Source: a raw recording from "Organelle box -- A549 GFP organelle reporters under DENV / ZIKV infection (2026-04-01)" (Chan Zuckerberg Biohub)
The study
Live A549 human lung adenocarcinoma cells, each well carrying one GFP-tagged organelle marker (SEC61B, TOMM20, EEA1 or CLTA), were filmed in 3D on a spinning-disk confocal, uninfected or after dengue or Zika virus was added. The collection allows one organelle to be compared across these conditions.

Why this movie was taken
It is one of 17 Zika fields with the CLTA marker (wells D5, D6), here well D6; 18 dengue and 17 uninfected fields share the marker. It was not chosen for what it shows and may be uneventful. Left: GFP-CLTA, marking clathrin-coated vesicles, a maximum projection that may not span the whole cell depth, shown at gamma 0.7; the brightest parts can saturate. Right: label-free phase, one plane. Scale 0.352 µm per pixel. Only four frames, at 0, 6, 12 and 18 h after the first; filming began a few hours after virus was added, dose not given. No channel reports which cells are infected. Cells can move, divide or detach unseen between frames. Bleaching, drift and focus are uncorrected. Fields of one well may overlap and are not independent replicates.

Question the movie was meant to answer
Do the distribution and brightness of the clathrin marker, or the cells' shape and number, change over 18 h in a Zika-infected well, and does any change differ from uninfected or dengue wells?

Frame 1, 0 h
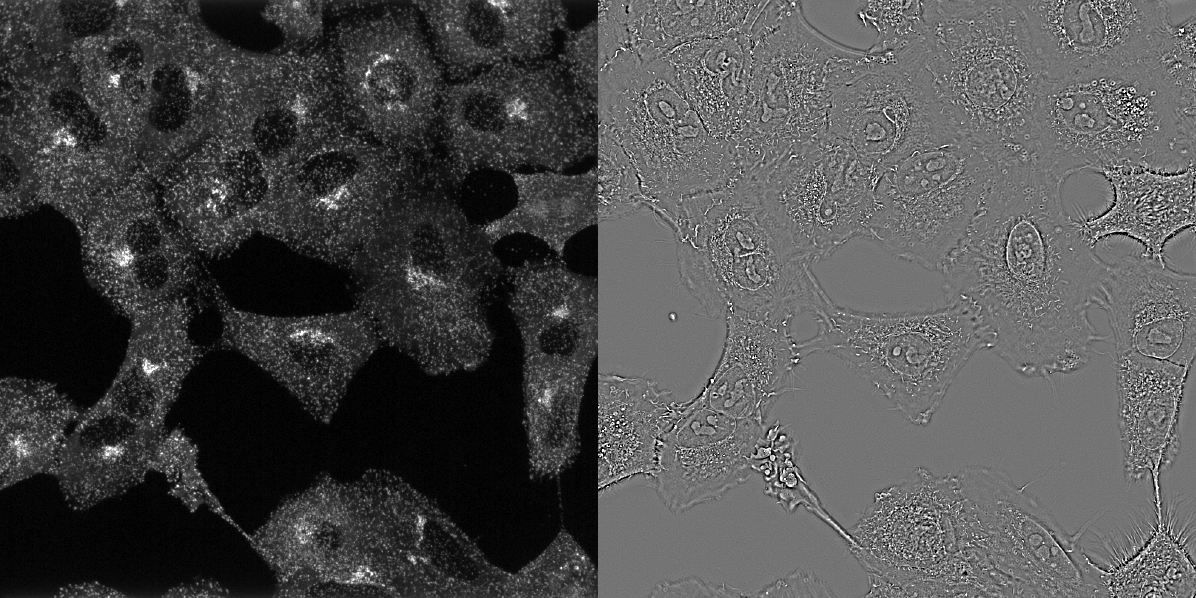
These A549 cells are running ordinary clathrin traffic, at least one is in mitosis, and nothing yet separates infected from uninfected cells. Clathrin light chain A is part of the three-legged triskelion that assembles into coats, so GFP-CLTA marks coats where they concentrate and unassembled clathrin as a cytosolic haze that is dim over the nuclei. The fine puncta scattered across each cell are probably mostly plasma-membrane pits and coated endosomal carriers, which the projection superimposes. The bright patch beside most nuclei fits the trans-Golgi network and nearby recycling endosomes, where clathrin sorts cargo such as lysosomal enzymes; in one cell it curves around the nucleus instead.

One thick, star-shaped cell at the right edge of the sheet, pulled into concave edges between its attachments, has no nuclear void or patch. It carries two hazy clathrin lobes split by a darker band, probably the two halves of a metaphase spindle around the chromosomes. CLTA concentrates on the mitotic spindle in other work [PMC2994903].

Zika enters by clathrin-mediated endocytosis, and in other work its capsid reaches late endosomes within 10-15 min [PMC6500006]. Because virus was added hours earlier, first-round uptake is probably largely past, and the film tests whether later infection disturbs this traffic or the cells.

Most cells are flat and spread, in an incomplete sheet with about a third of the field open. One narrow cell has a lumpy, contracted body and a long tail, and another is packed with vacuole-like granules beside its nucleus. Stress, migration or normal variation could explain both, so neither identifies infection.

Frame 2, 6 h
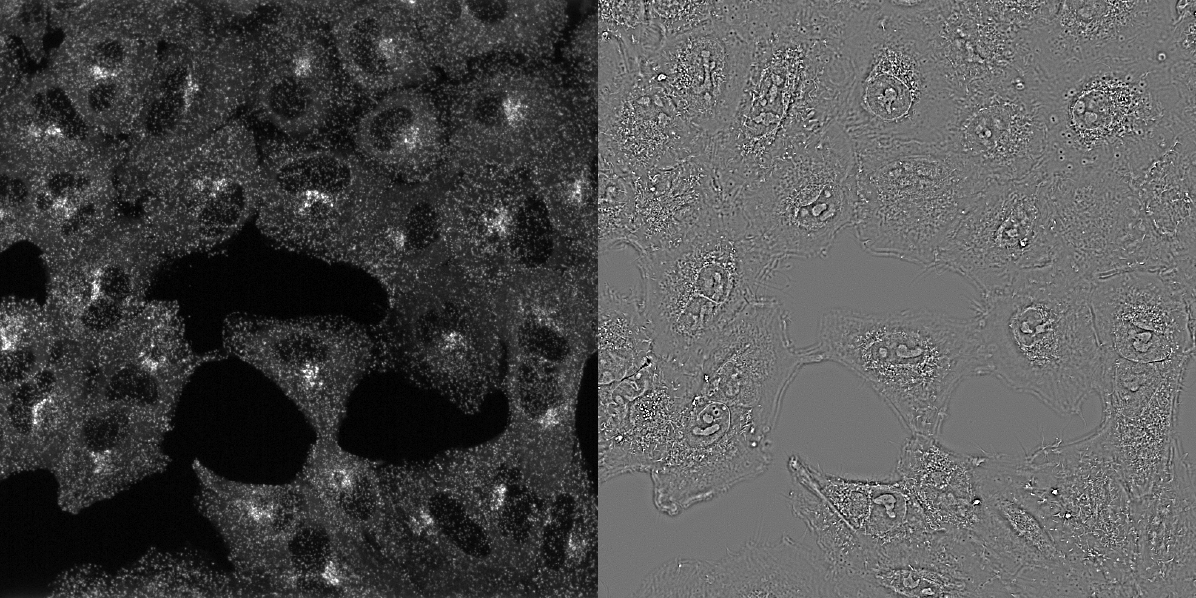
The cells are mainly migrating and spreading, with no visible loss of the clathrin system. Open substrate falls from about 31% to 17% of the field. The left-hand group has widened over bare substrate, and the triangular cell has met neighbours below it, although the gap above it has enlarged to nearly twice its area. This is probably actin-driven protrusion and shifting cell contacts; sheets in uninfected wells also close over the same six hours, though less here than in this field. Division contributes too: the star-shaped mitotic cell is gone and flat cells with ordinary nuclei and patches occupy its place, so it has probably finished dividing.

The cells keep dense clathrin puncta and compact juxtanuclear patches, so coats are still present at the periphery and probable trans-Golgi, though still images cannot measure uptake. In the triangular cell, the patch has moved from above the nucleus to below it, toward the new contact. The Golgi and centrosome often reorient during migration, so this need not be viral.

The contracted, tailed cell no longer occupies its place; it may have spread, moved or detached. The granule-filled cell apparently persists, still spread and attached, which argues against rapid death. No infection-specific change is evident.

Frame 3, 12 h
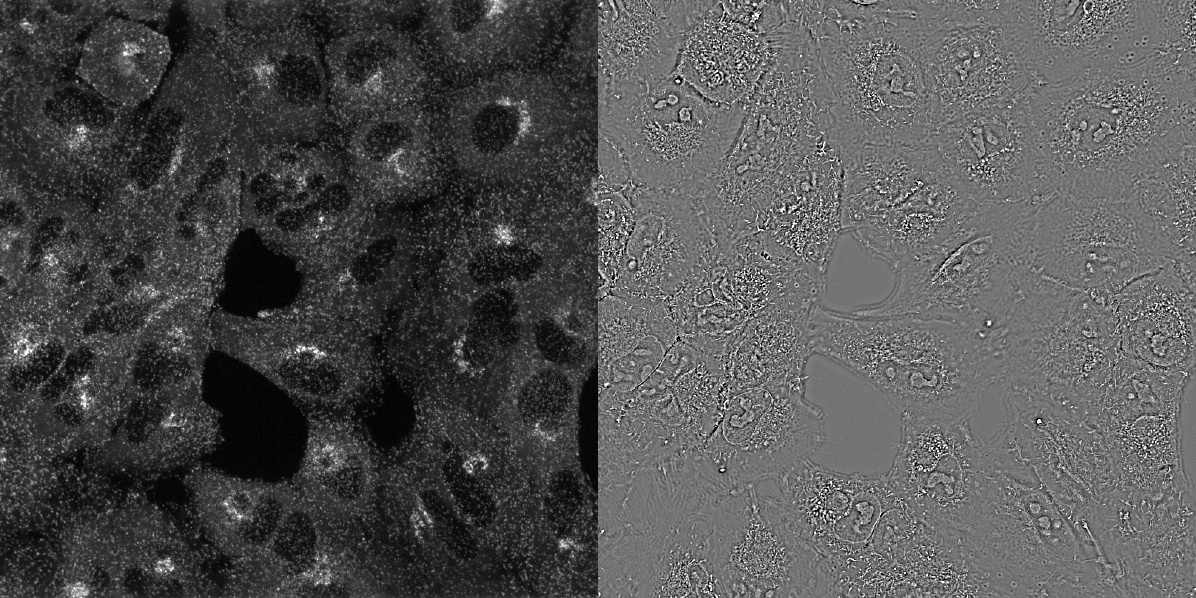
The cells have closed most of the open substrate, so the sheet is still spreading rather than losing cells. Open area falls from about 17% to 5-6%: the left-edge gap closed, the lower-left one nearly filled and the rest shrank. Cytoplasm in the lower left has a dimmer haze but nearly the usual density of puncta, which suggests flat lamellae or thin, newly arrived cells. The left-hand group looks more crowded, probably through migration plus divisions.

Puncta and juxtanuclear patches persist, so clathrin still assembles at both sites. The triangular cell, now broadly contacting the left group and recognisable by its one round and one curved nucleolus, has its patch above the nucleus again, which supports reversible repositioning over a lasting viral effect.

Two cells stand out. One near the upper left is compact and angular, with a haze about half again as bright as the field median and no dark nuclear void. It has thickened, possibly while entering or leaving mitosis, although it has no clear two-lobed spindle and simple contraction remains possible. Another, above the upper gap, has several dark nuclear lobes around its patch, where a cell with a single oval nucleus lay at 6 h. Zika replication membranes can indent the nucleus into a bean shape in other work [PMC8699624]. Failed division, overlapping cells or cell turnover could look similar, and uninfected A549 fields also show lobed nuclei around a clathrin patch, so infection remains unproven.

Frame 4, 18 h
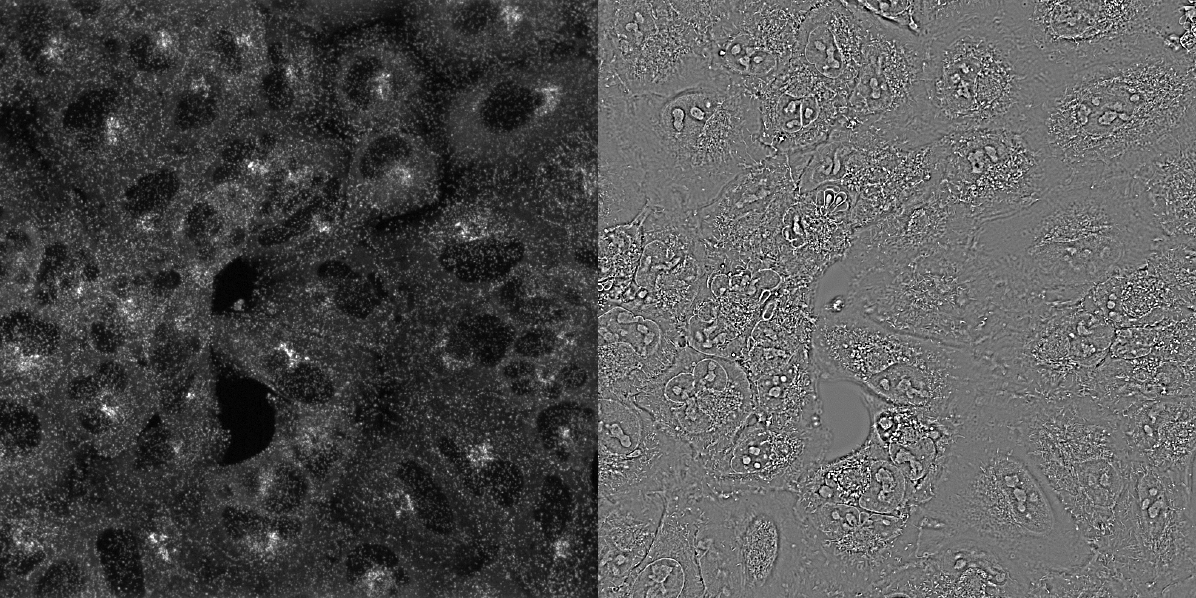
The sheet has nearly closed, with about 2% of the field still open, and the CLTA-labelled clathrin system is still in place at the end. The two central gaps have shrunk, the gap to their right has filled and the right-edge one is almost gone, through continued lamellar spreading and an increase in cells: roughly 47 nuclei are visible, against about 28 at the start. Division and inward migration both probably contribute. There is no sign of widespread detachment.

Puncta still cover the cells at nearly the same density, and most nuclei keep a juxtanuclear patch, so clathrin still assembles on membranes, though cargo flux is not measured. The patches occupy a smaller share of the cell area than at 12 h, mainly because they stand out less from the haze. They shrink similarly in uninfected fields, so crowding, cell thickness or bleaching explains this better than infection.

The compact upper-left cell has been replaced by several flat cells with separate nuclei and patches, which fits a completed division, though respreading or movement is not excluded. Phase now shows more sharply outlined, folded or vacuole-like bodies in the left group and beside the lower gap. Zika can cause vacuolation in other work [PMC7697661] and deform nuclei [PMC8699624]. Uninfected fields at this time also contain folded nuclei and some vacuole-filled cells, so with infected cells unmarked these bodies cannot be called viral.

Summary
Clathrin triskelia, containing the tagged light chain, assemble into coats that sort cargo at the plasma membrane, endosomes and trans-Golgi network. From 0 to 18 h, GFP-CLTA keeps this arrangement: scattered puncta, a cytosolic haze, and a patch beside most nuclei that is probably trans-Golgi and recycling endosomes.

The sheet changes more. Open substrate falls from about 31% of the field at 0 h to 17, 5-6 and 2% at 6, 12 and 18 h. By 6 h the left group has spread and the triangular cell has met neighbours below, although the gap above it has enlarged. By 18 h two small central gaps remain. Visible nuclei rise from roughly 28 to 47, so cells are added as well as spread. One cell at 0 h carries what is probably a clathrin-decorated metaphase spindle, so the population is dividing; migration into the field probably adds more.

The contracted, tailed cell of 0 h is not recognisable later. The compact cell of 12 h gives way to several flat cells, which fits division but does not prove it. By 18 h some crowded cells contain sharply outlined bodies, and patches stand out less from the haze.

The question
Within this movie, the distribution of clathrin barely changes: puncta density falls about 8% over 18 h, the median level of cell area about 6%, and there is no collapse or redistribution. Bleaching and focus are uncorrected, so these small falls need no biological cause. Shape, coverage and number do change, through spreading and an increase in cells, without widespread detachment.

Compared with two uninfected fields, one dengue field and two other Zika fields, nothing here is specific to Zika. Open area shrinks in all of them. Puncta density falls 5-13% in the uninfected fields, and the share of cell area taken by patches falls in all. Folded or lobed nuclei and a vacuole-filled cell occur in uninfected fields too. The dengue field had more open substrate and, at the end, smaller patches, but one field cannot establish a difference between viruses. These few fields could miss a modest effect or one confined to a minority of infected cells, which are unmarked. The film may also end too early: Zika's effect on A549 adhesion was most pronounced about three days after infection in other work [PMC9431523].

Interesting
1. The triangular cell's patch lies above its nucleus at 0 h, below at 6 h and above again at 12 and 18 h. This could be reversible Golgi–centrosome reorientation as contacts form. The positions are clear, and the cell's one round and one curved nucleolus support its identity. Filming every few minutes with Golgi and centrosome markers would test it.

2. A thick cell at 0 h has two hazy clathrin lobes on either side of a darker band and no nucleus, and another Zika-well cell shows the same at 6 h. CLTA concentrates on the mitotic spindle in other work [PMC2994903], so these are probably metaphase spindles. Confidence is fairly high; DNA and tubulin labels would confirm it. The marker could then also report mitosis in every condition.

3. One cell at 12 h has several dark nuclear lobes around a central patch, where a cell with one oval nucleus lay at 6 h. It could be multinucleate after failed division, or have one nucleus indented by Golgi or viral replication membranes; overlapping cells are also possible. Uninfected cells show similar lobes, so infection is not needed. Confidence in any cause is low. DNA, lamin and viral NS3 or dsRNA staining would separate these.

4. The cell packed with vacuole-like granules at 0 h apparently persists, with fewer obvious granules by 12 h and its patch still beside the nucleus. It may have cleared swollen endolysosomes or lipid droplets, though focus could mislead. Confidence is low to moderate; LysoTracker and a lipid dye with frequent z-stacks would test it.

